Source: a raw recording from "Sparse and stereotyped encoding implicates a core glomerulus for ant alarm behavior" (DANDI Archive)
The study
The authors image odour-evoked calcium responses in the antennal lobe, the brain's first smell centre, of living clonal raider ants (Ooceraea biroi). They ask how alarm pheromones are represented across glomeruli and how alike this is between individuals, also testing general odorants and a paraffin oil control.

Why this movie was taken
It is one of many recordings, from the general odorant set. A 60-day-old transgenic worker (ObirOrco-QF2, 15xQUAS-GCaMP6s, ie1-DsRed) received 48% ethylpyrazine from 2.3 to 7.3 s. GCaMP6s in olfactory sensory neuron axons brightens as calcium rises. Right antennal lobe; up is lateral, right is anterior, though the picture may be rotated or mirrored. Two-photon, 40 volumes about 1.2 s apart, 0 to 47.18 s; 0.385 µm per pixel. Left: fluorescence, a maximum projection of 8 of 33 planes (35-140 µm deep, 15 µm apart), dim planes brightened up to 5-fold. Right: largest dF/F among those planes against the first two volumes, black 0% or less, white +639%; falls are not shown. Depth is lost and tissue between planes is missing. Sideways shifts were corrected, but not depth drift or bleaching; movement can cause speckle, patches or bright edges at right.

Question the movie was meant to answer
Does calcium in the antennal lobe change around ethylpyrazine delivery, and if so where, when and for how long?

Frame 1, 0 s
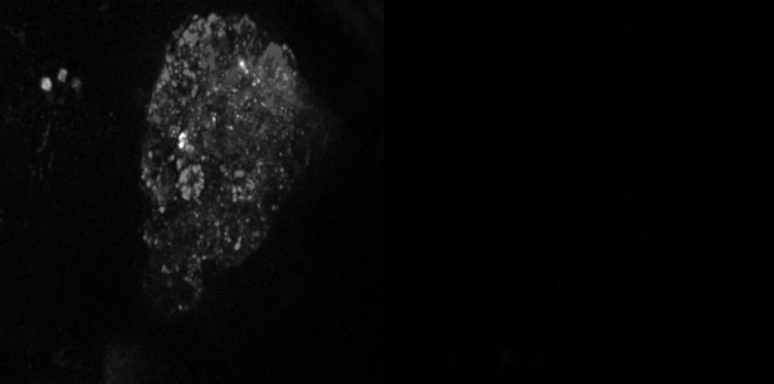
The antennal lobe, the ant's first smell centre, is at rest before the odour arrives. Olfactory sensory neurons in the antenna carry odorant receptors paired with the co-receptor Orco, and their axons run to the lobe and end in glomeruli. From work on other insects and ants, neurons sharing a receptor generally converge on the same glomerulus, and this species has about 500 of them. Odour binding depolarises the neuron, spikes reach the axon terminals, and calcium entering there drives transmitter release onto projection neurons and local interneurons. GCaMP6s sits in the sensory axons, so it reports the input to each glomerulus, not the lobe's output.

The resting sensor outlines the whole lobe as a patchwork of terminal clusters, including one ring-like group. Brighter patches may hold more sensor, more axons or more resting calcium; one image cannot separate these. The few bright bodies outside the lobe are of uncertain identity, possibly labelled cell bodies.

The dF/F map is almost black, but this volume is part of its own baseline, so it shows only that the reference is steady, not that the axons are silent. Ethylpyrazine, arriving at 2.3 s, will test whether calcium rises in a few glomeruli or many, and how long it lasts.

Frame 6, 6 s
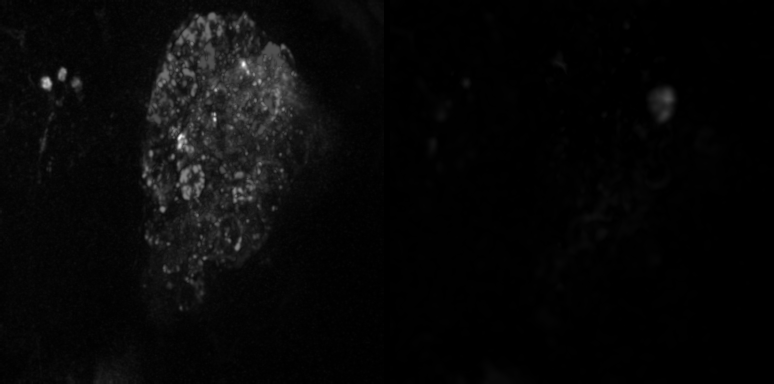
One compact patch at the lobe's edge, probably a single glomerulus, is now taking calcium into its sensory axon terminals. It lies on the margin next to the hazy, brighter region, nominally anterior. The patch is still dark at 4 s, faint at 5 s and clearly stronger at 6 s, with the odour still on. The rise starts more than a second after the nominal onset, probably because odour transit, the slow GCaMP6s rise and volume sampling all add delay. The likeliest reading is that neurons sharing an ethylpyrazine-sensitive receptor are firing and converge there, although nearby glomeruli at other depths could overlap in this projection.

Most of the sampled lobe shows no comparable rise, so the strong input is sparse so far. The faint mesh across it is probably slight movement, because the terminals at the medial tip shift in the same volume.

Outside the lobe, the bright bodies and a thin process beneath them also brighten slightly, the process beginning before the glomerulus does. Olfactory sensory neurons keep their cell bodies in the antenna, so these bodies are unlikely to be theirs; small depth drift is the simplest explanation.

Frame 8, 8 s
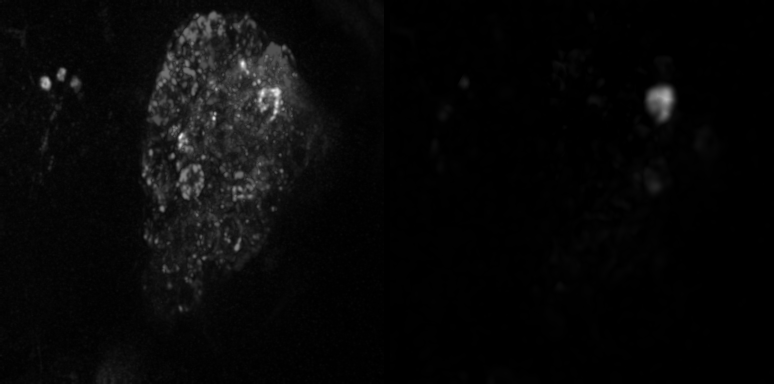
The responding glomerulus keeps loading its sensory terminals with calcium: its dF/F climbs at 7 s and again at 8 s, reaching a several-fold rise, just after the odour's nominal end at 7.3 s. Lingering odour, ongoing firing and slow GCaMP6s kinetics could each carry the rise past the cutoff. In the raw signal its terminals now stand out as a bright ring, about 10 µm across, around a dimmer core, which strengthens the single-glomerulus reading. In several other insects, sensory axons favour the glomerular rim.

A second patch, nominally medial to the first along the same margin, builds from a trace at 6 s to a weak but clear rise at 8 s. It is probably another glomerulus receiving later or weaker input, perhaps from less sensitive receptors.

Two fainter rises emerge over the same volumes: an arc just lateral to the main glomerulus, from 7 s, and a dim patch at the nominally anterior edge, from 6 s. Their timing fits weak odour input, but both are near the limit of what movement could produce.

The mesh across the lobe thins but has not gone. The process outside stops brightening while the main glomerulus still rises, weakening any link to the odour response.

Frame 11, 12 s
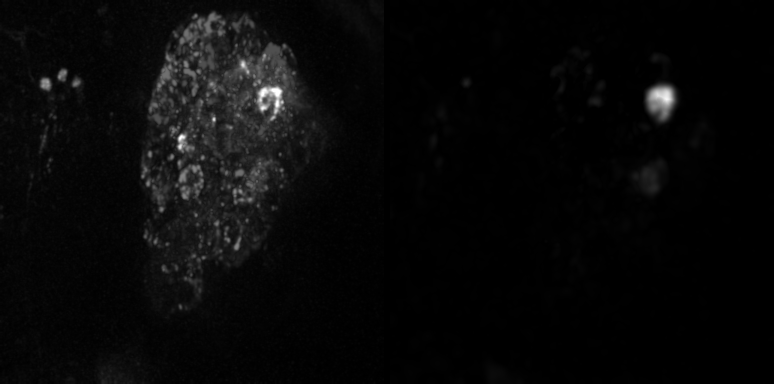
The main glomerulus keeps loading its sensory terminals almost five seconds after the nominal odour end. Its dF/F still rises through 10, 11 and 12 s, in smaller steps than during the first climb, so the response is slowing but not yet level. GCaMP6s in other neurons usually begins to fall within a second or two of the last spikes, so slow sensor kinetics alone fit poorly. Continued calcium entry is more likely, probably because ethylpyrazine lingers in the airstream or on the antenna, or the neurons keep firing after it leaves. In fruit flies, some odorants keep their receptor neurons firing for minutes after a half-second puff [PMC4735300]. Slow calcium clearance or sensor saturation could flatten the curve too.

The second, medial patch strengthens to about 11 s, then dims slightly by 12 s. Weaker input may be ending sooner, though one volume's dip is not yet a decay.

Faint fragments in the lateral lobe flare at 11 s and partly fade at 12 s, in step with a brief change of the anatomy there, so they are more like movement than odour input.

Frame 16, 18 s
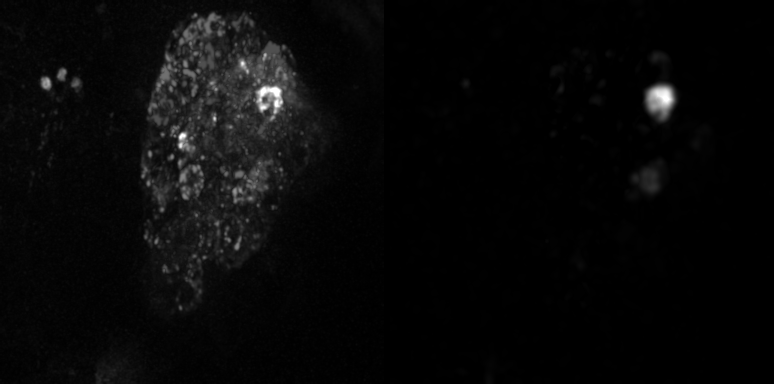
The main glomerulus climbs until about 15 s and then holds: its sensory terminals gain roughly another 15% in dF/F between 12 and 15 s and then stay nearly level to 18 s, with no clear decay almost eleven seconds after the nominal odour end. A plateau this long needs calcium entry to keep roughly balancing removal, which favours lingering ethylpyrazine or continued firing over slow GCaMP6s decay. Sensor saturation could still hide a modest fall in calcium.

The second, medial glomerulus also stays active. It recovers at 13 s to its strongest so far, then remains weak but clear through 18 s, so its dip at 12 s was flicker, not the start of a decay. Two unequal inputs that both persist fit a shared cause, such as odour remaining at the antenna, though this movie cannot test that.

The faint arc just lateral to the main glomerulus has grown with it and persists, so it may be weak input to a neighbour, although an edge effect is possible. The brightest tissue beside it appears to be at the recording's ceiling, where a rise could not show. A mesh across the medial lobe comes and goes at 13 to 15 s, probably movement.

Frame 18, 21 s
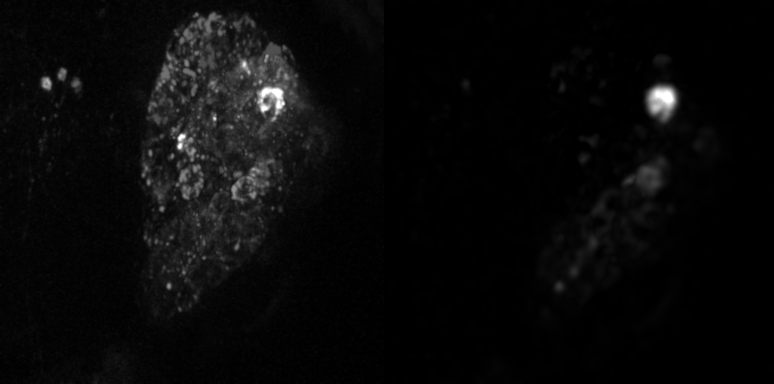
The main glomerulus keeps its sensory terminals loaded with calcium through 21 s, nearly fourteen seconds after the nominal odour end and still without clear decay. The second, medial glomerulus also holds its weak rise, so both inputs outlast the odour pulse.

The medial lobe itself has probably moved. A mesh of raised dF/F, barely present at 19 s, spreads through it at 21 s, but the anatomy changes too: terminal clusters fade, the ring of terminals at the medial tip disappears, and a rounded cluster beside the second glomerulus becomes clearer. Calcium entry alone would brighten terminals in place, whereas a depth shift or tilt would bring different ones into the sampled planes. The lateral lobe changes much less, so the tissue probably deformed unevenly, perhaps through muscle contraction or haemolymph pumping. The mesh is therefore poor evidence for a late wave of odour input, though weak activity beneath it cannot be excluded, and small changes in the second glomerulus are now less trustworthy.

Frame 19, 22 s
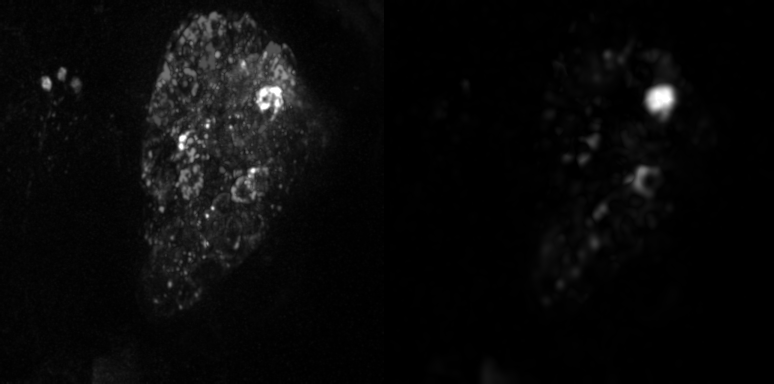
The lobe appears to be still moving through the sampled planes, while the main glomerulus keeps its sensory terminals loaded with calcium at 22 s. Its dF/F stays near peak despite the shift, so the strong input is probably real and continuing, although its small shape change is not.

The second glomerulus turns from a filled, weak patch into a brighter C-shape around a dark core. Its raw terminals change with it, from a rounded cluster to an open ring with bright points. A new optical section through rim-packed terminals, or through a neighbour, explains this better than calcium leaving the core within one volume.

The medial mesh breaks up and scattered fragments strengthen laterally, so the movement now reaches beyond the medial lobe. A faint patch also brightens outside the lobe, beyond its medial tip, where no glomeruli are seen, again favouring displacement. None of these fragments is good evidence for newly recruited glomeruli.

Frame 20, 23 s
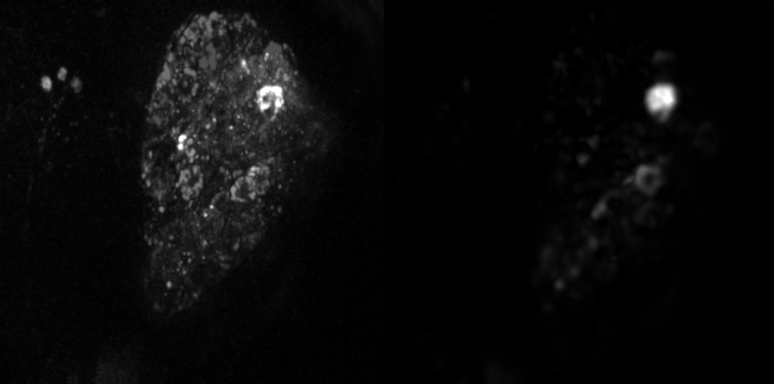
The medial lobe moves still further out of its earlier section, while the lateral lobe eases back and the main glomerulus still holds its sensory terminals loaded with calcium almost sixteen seconds after the nominal odour end. Its dF/F and raw terminal ring barely change while fragments elsewhere come and go, so sustained input remains the best reading.

Most lateral fragments fade within this one volume, and the patch beyond the medial tip weakens too, as expected if that tissue is returning. The medial terminals, by contrast, resemble their resting pattern even less than at 22 s, and their mesh persists, so the lobe is deforming unevenly. The second glomerulus closes from a C into a weaker but more complete ring, while its raw terminals regain the rounded cluster seen at 21 s beside an open ring. Its rim signal may be genuine calcium, but its dimming cannot be called a decay while the section is changing.

A curved strand medial to it persists, perhaps terminals along a neighbour's rim. The faint arc lateral to the main glomerulus is still there. The strand fits displacement; the arc, present since early in the response, could be weak input.

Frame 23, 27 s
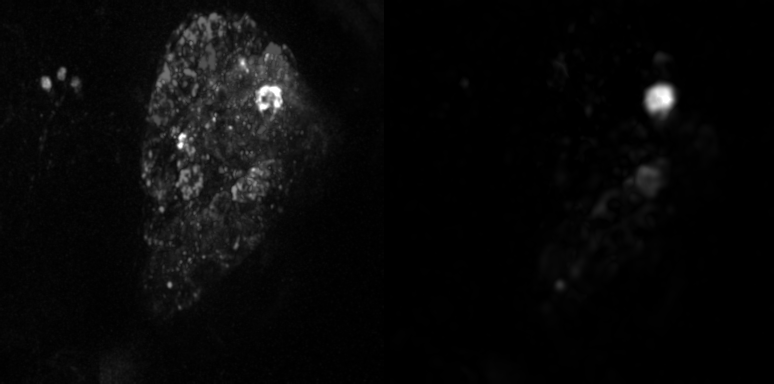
The main glomerulus still holds its sensory terminals loaded with calcium at 27 s, almost twenty seconds after the nominal odour end, with dF/F near peak and no clear decay. Its rim of terminals stays bright while fragments elsewhere come and go, so continued calcium entry remains the best reading.

The medial lobe is farthest from its resting section at 24 and 25 s and only partly back at 27 s, when a broad medial mesh, part of the strand and a bright spot near the tip remain. The second glomerulus probably kept its weak input through this movement. Its rim reopens into a C at 24 and 25 s, and by 27 s its dF/F is again a dim, filled patch, as before the disturbance, while its raw terminals become a more diffuse cluster. Calcium need not have left and refilled the core; a shifting section explains the change more simply.

Central fragments strengthen at 24 s and are mostly gone by 27 s, so displacement is easing there first. The faint arc lateral to the main glomerulus persists, modestly strengthening the case for weak neighbouring input, though an edge effect remains possible.

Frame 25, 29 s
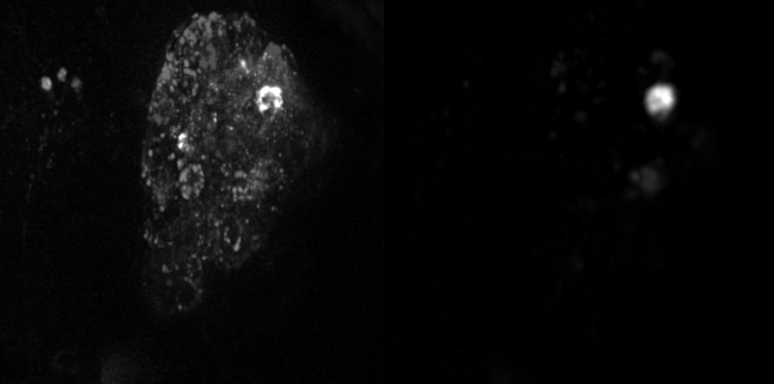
The medial lobe has now largely returned to its pre-disturbance section, while both inputs persist. The mesh thins at 28 s, when the terminals are still displaced, and is nearly gone at 29 s, just as the ring of terminals reappears at the medial tip and the rounded cluster beside the second glomerulus breaks into separate points. Signal and anatomy reverting together strongly support movement rather than a late wave of calcium.

The second glomerulus keeps a weak, slightly uneven dF/F patch in this restored section, only a little weaker than at 16 to 18 s, before the disturbance. That makes real sustained input more credible. The main glomerulus still holds its sensory terminals near peak calcium almost twenty-two seconds after the nominal odour end. Lateral to it, the faint arc is still present; its persistence favours weak neighbouring input, though an edge effect is still possible.

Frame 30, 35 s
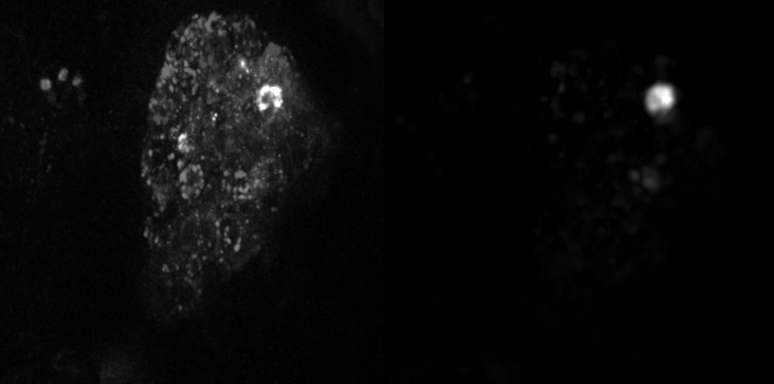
The main glomerulus still holds its sensory terminals loaded with calcium almost twenty-eight seconds after the nominal odour end. Its dF/F at 35 s is only about a tenth below its 22 to 25 s high, a change small enough for bleaching or a slight change of section, and its terminal rim now looks more like a horseshoe, probably for the latter reason. Lingering odour or prolonged firing still explains this better than slow GCaMP6s decay alone, and saturation could conceal a modest fall.

The second glomerulus also stays active, but its patch is dimmer and less even from 33 to 35 s. It is already down by about a quarter at 33 s compared with 29 s, although the surrounding terminals are nearly back in their resting section, so its input is probably starting to wane. The medial mesh that returns at 34 and 35 s, as the ring of terminals at the medial tip becomes harder to see, marks renewed slight displacement and makes the exact size of the fall uncertain. The lateral arc beside the main glomerulus persists but weakens by 35 s, in line with fading weak input, though that remains unproven.

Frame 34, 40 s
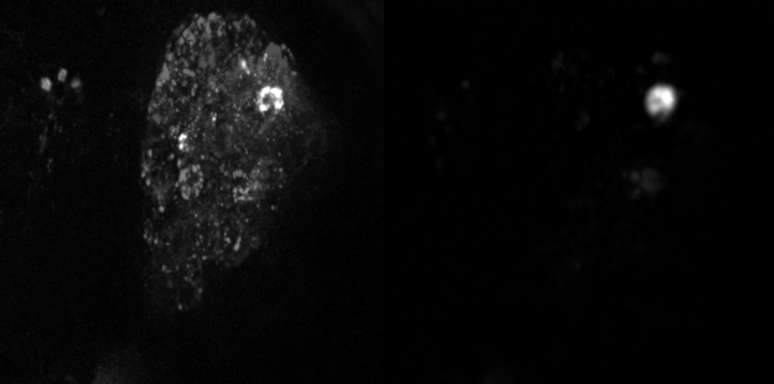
The second glomerulus still receives weak input, but less than before: at 40 s, with the medial terminals again close to their resting section, its dF/F is about two thirds of what it was at 29 s. Its faint patch persists from 36 to 40 s and brightens briefly at 39 s, when a strand of raised signal runs through the medial lobe and is nearly gone one volume later. That is too brief and patchy to read as a new odour response. The fall in a matched section supports slow waning of input, with bleaching perhaps adding a little.

The main glomerulus still holds its sensory terminals at about nine tenths of its highest dF/F almost thirty-three seconds after the nominal odour end. Its horseshoe of terminals stays bright, so calcium entry probably continues, unless saturation hides a modest fall.

The arc just lateral to it recovers slightly from 38 to 40 s. It has been present since early in the response, so this is not late recruitment; small bright points in the raw tissue there and the faint return of the process outside the lobe over these volumes make a small displacement likely.

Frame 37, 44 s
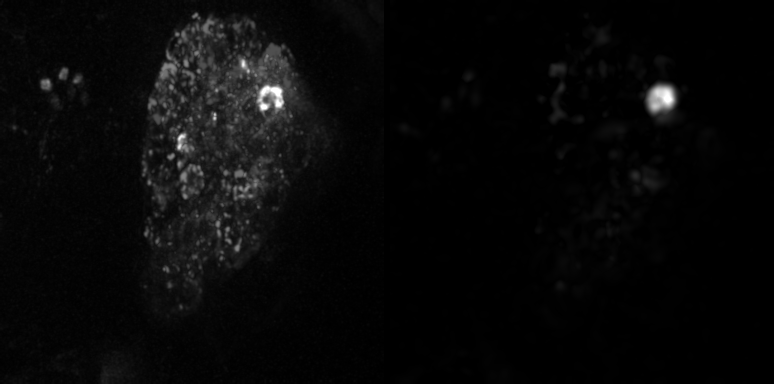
The lobe is moving again beneath two persistent inputs. Along its nominally posterior lateral edge, dF/F fragments appear at 41 s, weaken at 42 s and return more strongly at 44 s as a curved strand. The terminals there switch in step: a hooked cluster at the margin appears at 41 s, is lost at 42 s and returns at 44 s. Such back-and-forth changes in anatomy point to tissue rocking through the sampled planes, rather than newly recruited glomeruli. A faint medial mesh builds over the same volumes as the ring at the medial tip blurs, so it probably has the same cause.

The main glomerulus is little affected, its sensory terminals still holding dF/F at about nine tenths of its maximum almost thirty-seven seconds after the nominal odour end. The second glomerulus keeps a weak patch that continues its slow dimming at 41 and 42 s, when the tissue is fairly steady; the further drop and uneven look at 44 s coincide with the movement and cannot be separated from it. The arc lateral to the main glomerulus fades gently after 41 s, as waning weak input or a shifting section would both produce.

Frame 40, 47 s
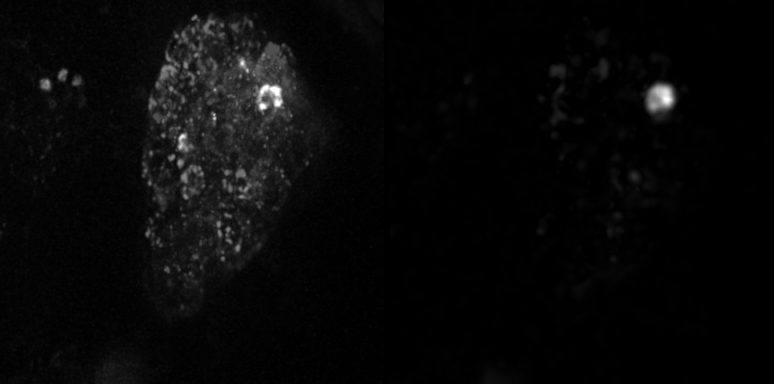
The main glomerulus ends the recording with its sensory terminals still strongly loaded with calcium almost forty seconds after the nominal odour end, but no longer near peak: its dF/F slips from 45 s to about three quarters of its 22 to 25 s high. The lobe is rocking and slightly dimmer by now, so this may be the start of a decay or partly a change of section. Lingering odour and prolonged firing remain the likeliest causes of the long input. The same glomerulus responds only weakly to isopropanol in another recording and largely recovers within that trial, so slow clearance or a slow sensor is unlikely to be the main cause.

The second glomerulus fades further. Its broad, faint patch thins from 44 s and is almost gone at 47 s, leaving mainly one bright point beside it, while its raw terminals also look less diffuse. This completes a waning already under way, although movement exaggerates it: the posterior lateral strand weakens at 45 s and returns at 46 and 47 s, and the medial tip blurs again.

Overall, calcium rises during odour delivery in one strong and probably one weaker glomerulus, with no convincing widespread recruitment in the sampled planes. Isopropanol, delivered the same way to this ant, raises the main site by only a few tens of per cent, so airflow or solvent cannot easily explain its several-fold rise. The second site also responds briefly to isopropanol, so its input may be less specific.

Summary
Olfactory sensory neurons carry odour signals from the antenna into antennal lobe glomeruli, where calcium entering their terminals drives transmitter release onto the lobe's own neurons. GCaMP6s here reports that input. The main glomerulus showed no rise at 4 s, a faint one at 5 s and a clear one at 6 s, during the 2.3 to 7.3 s pulse. Its terminals kept gaining calcium after the nominal odour end, climbed until about 15 s, held, read slightly higher at 21 to 25 s while the lobe was displaced, stayed at about nine tenths of that high to 44 s and slipped to about three quarters by 47 s. A second glomerulus, nominally medial along the same margin, rose weakly from about 6 to 8 s, was strongest before the lobe moved at 13 to 14 s, waned from about 33 s and was almost gone at 47 s. A faint lateral arc and a dim anterior patch rose from 6 to 8 s and may be further weak input. The medial lobe was displaced from about 21 to 28 s, farthest at 24 to 25 s, and again, less strongly, after 34 s. Meshes and strands of apparent signal came and went with changing anatomy, so they are poor evidence for activity.

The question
Largely answered for one glomerulus. Calcium in sensory terminals rises during delivery in one strong glomerulus at the nominally anterior margin (absent at 4 s, clear at 6 to 8 s) and, more weakly, in a probable second one medial to it (8 to 18 s). The first is still at about three quarters of its high at 47 s, so about forty seconds is a minimum. The second wanes over the later half, though movement blurs its end. Most of the sampled lobe shows no convincing rise, but tissue between planes is missing and the brightest lateral patch seems to be at the recording's ceiling. Another ethylpyrazine trial in this ant gives a strong, long-lasting rise at the same site, starting later. Isopropanol, delivered the same way, gives only a weak, short rise there, so airflow or solvent is an unlikely cause. For the second glomerulus, which also responds briefly to isopropanol and is not clear in the repeat, this is unsettled. A paraffin oil trial was not compared.

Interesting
1. Input outlasts the pulse. The main glomerulus keeps most of its signal for forty seconds after odour offset, and other ants given ethylpyrazine also show strong anterior responses lasting to the end of the recording. The same glomerulus largely recovers after isopropanol within one trial, so slow sensor kinetics are an unlikely cause. Lingering odour or prolonged firing could explain it; in fruit flies some odorants keep receptor neurons firing for minutes [PMC4735300]. I am confident of the persistence, not its cause. Test with odour-sensor traces, lower doses, longer recordings and antennal electrophysiology.

2. Responding terminals form a ring or horseshoe around a dim core (12, 23, 35 and 47 s). Sensory axons may favour the rim, leaving the core to other neurites. Moderately sure, because projection and section affect shape. Test with finely spaced stacks and staining for synapses and projection neurons.

3. The two inputs differ in strength and in ending: the second wanes in matched sections while the main one holds. Receptors of different sensitivity could encode concentration, or the second may be less selective. In some other ants, pyrazines serve as trail or alarm signals [PMC5803209], so the strong glomerulus might also respond to these; that is a guess. Moderate confidence in the waning, low in its meaning. Test with dose series, related pyrazines, oil controls, depth-motion correction and repeats across ants.

